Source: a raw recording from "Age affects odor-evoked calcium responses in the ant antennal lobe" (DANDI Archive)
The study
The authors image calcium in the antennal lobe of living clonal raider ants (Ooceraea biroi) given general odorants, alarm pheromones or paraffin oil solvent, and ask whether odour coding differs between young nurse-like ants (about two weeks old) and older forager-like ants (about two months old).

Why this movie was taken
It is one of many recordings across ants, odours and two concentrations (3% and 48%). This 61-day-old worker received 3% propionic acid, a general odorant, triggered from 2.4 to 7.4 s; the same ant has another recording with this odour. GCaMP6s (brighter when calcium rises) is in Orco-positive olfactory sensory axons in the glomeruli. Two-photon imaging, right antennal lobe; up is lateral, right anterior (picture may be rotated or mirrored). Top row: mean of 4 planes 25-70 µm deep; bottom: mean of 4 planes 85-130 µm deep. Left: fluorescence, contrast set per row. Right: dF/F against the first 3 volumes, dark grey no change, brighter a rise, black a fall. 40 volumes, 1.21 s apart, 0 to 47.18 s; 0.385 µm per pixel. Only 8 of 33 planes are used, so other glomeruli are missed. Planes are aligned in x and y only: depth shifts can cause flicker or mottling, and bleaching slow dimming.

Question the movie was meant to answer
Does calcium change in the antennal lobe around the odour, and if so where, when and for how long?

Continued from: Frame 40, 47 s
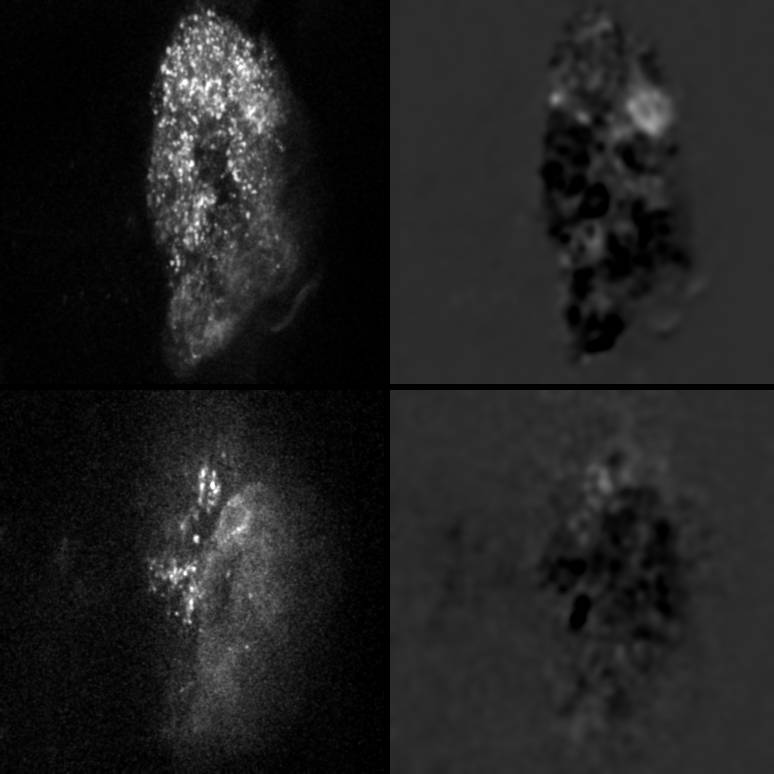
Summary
Orco-positive sensory neurons carry odour signals from the antenna into the antennal lobe. Odour-driven spikes should admit calcium into their terminals and brighten GCaMP6s in particular glomeruli. At 0 s the terminals show no patterned change. During the propionic acid puff the lobe shifts, and a faint deep oval rises by up to about 20% and is gone a second after offset; it does not recur in the ant's other recording with this odour, so it is probably movement. From about 10 s, much of the shallow posterior and medial neuropil falls below baseline and mostly stays there, probably through depth drift and some bleaching. One glomerulus, about 14 µm wide, on the anterior edge of the lateral shallow neuropil behaves differently. A streak on its rim is clear by 13 s, a ring forms by 18 s, and the signal climbs to about 50% at 27 s and 60% at 42 s before easing to 41% at 47 s. The same glomerulus rises in the same way in the repeat but not in the ant's ethylpyrazine recording, so a slow, lasting calcium response to propionic acid is likely. Smaller deep lateral rises come and go with movement.

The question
Calcium probably does change, in one sampled glomerulus on the anterior edge of the lateral shallow neuropil. It starts about four to six seconds after the 2.4-7.4 s puff, is a clear ring at 18 s, remains strong at 24, 36 and 47 s, and outlasts the recording. The late start argues against a simple odour-locked response, but the repeat shows the same place, rim onset and near-equal timing, and another ant given the same odour also develops lasting focal rises, one of them late. In flies, receptor-neuron terminals hold calcium high through long odours (PMC6581506), and some responses outlast the odour (PMC5960692). Two recordings from one ant do not prove odour specificity: the ethylpyrazine recording samples slightly different planes, and a solvent recording was not compared. The deep oval at 4-7 s is not a convincing response, and the widespread darkening cannot be read as inhibition. Responses in unsampled glomeruli, or in Orco-negative neurons such as those using ionotropic receptors, would be missed.

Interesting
First, the response is late and long. Slow arrival or lingering of the acid near the antenna, or prolonged firing of the sensory neurons, could explain it; I am fairly sure of the repeatable rise, not of its cause. Measuring the odour at the antenna and recording for several minutes, with paraffin oil as control, would separate these.

Second, the glomerulus lights up from its rim inward, starting at the same rim spot in the repeat, and keeps a darker core at 24 and 47 s. Sensory axons may end mainly around its rim; in honeybees, axons from one sensillum type are mainly restricted to the outer regions of glomeruli (PMC4148592). A structural z-stack with a calcium-insensitive red label would test this.

Third, a compact dark patch on the posterior side of the shallow lobe is present by 10 s, grows by 24 s and persists, though it breaks up by 47 s. The same region darkens in the repeat and, more weakly and reversibly, with ethylpyrazine, so drift or bleaching is likelier than odour-driven suppression. Depth-corrected repeats would tell.

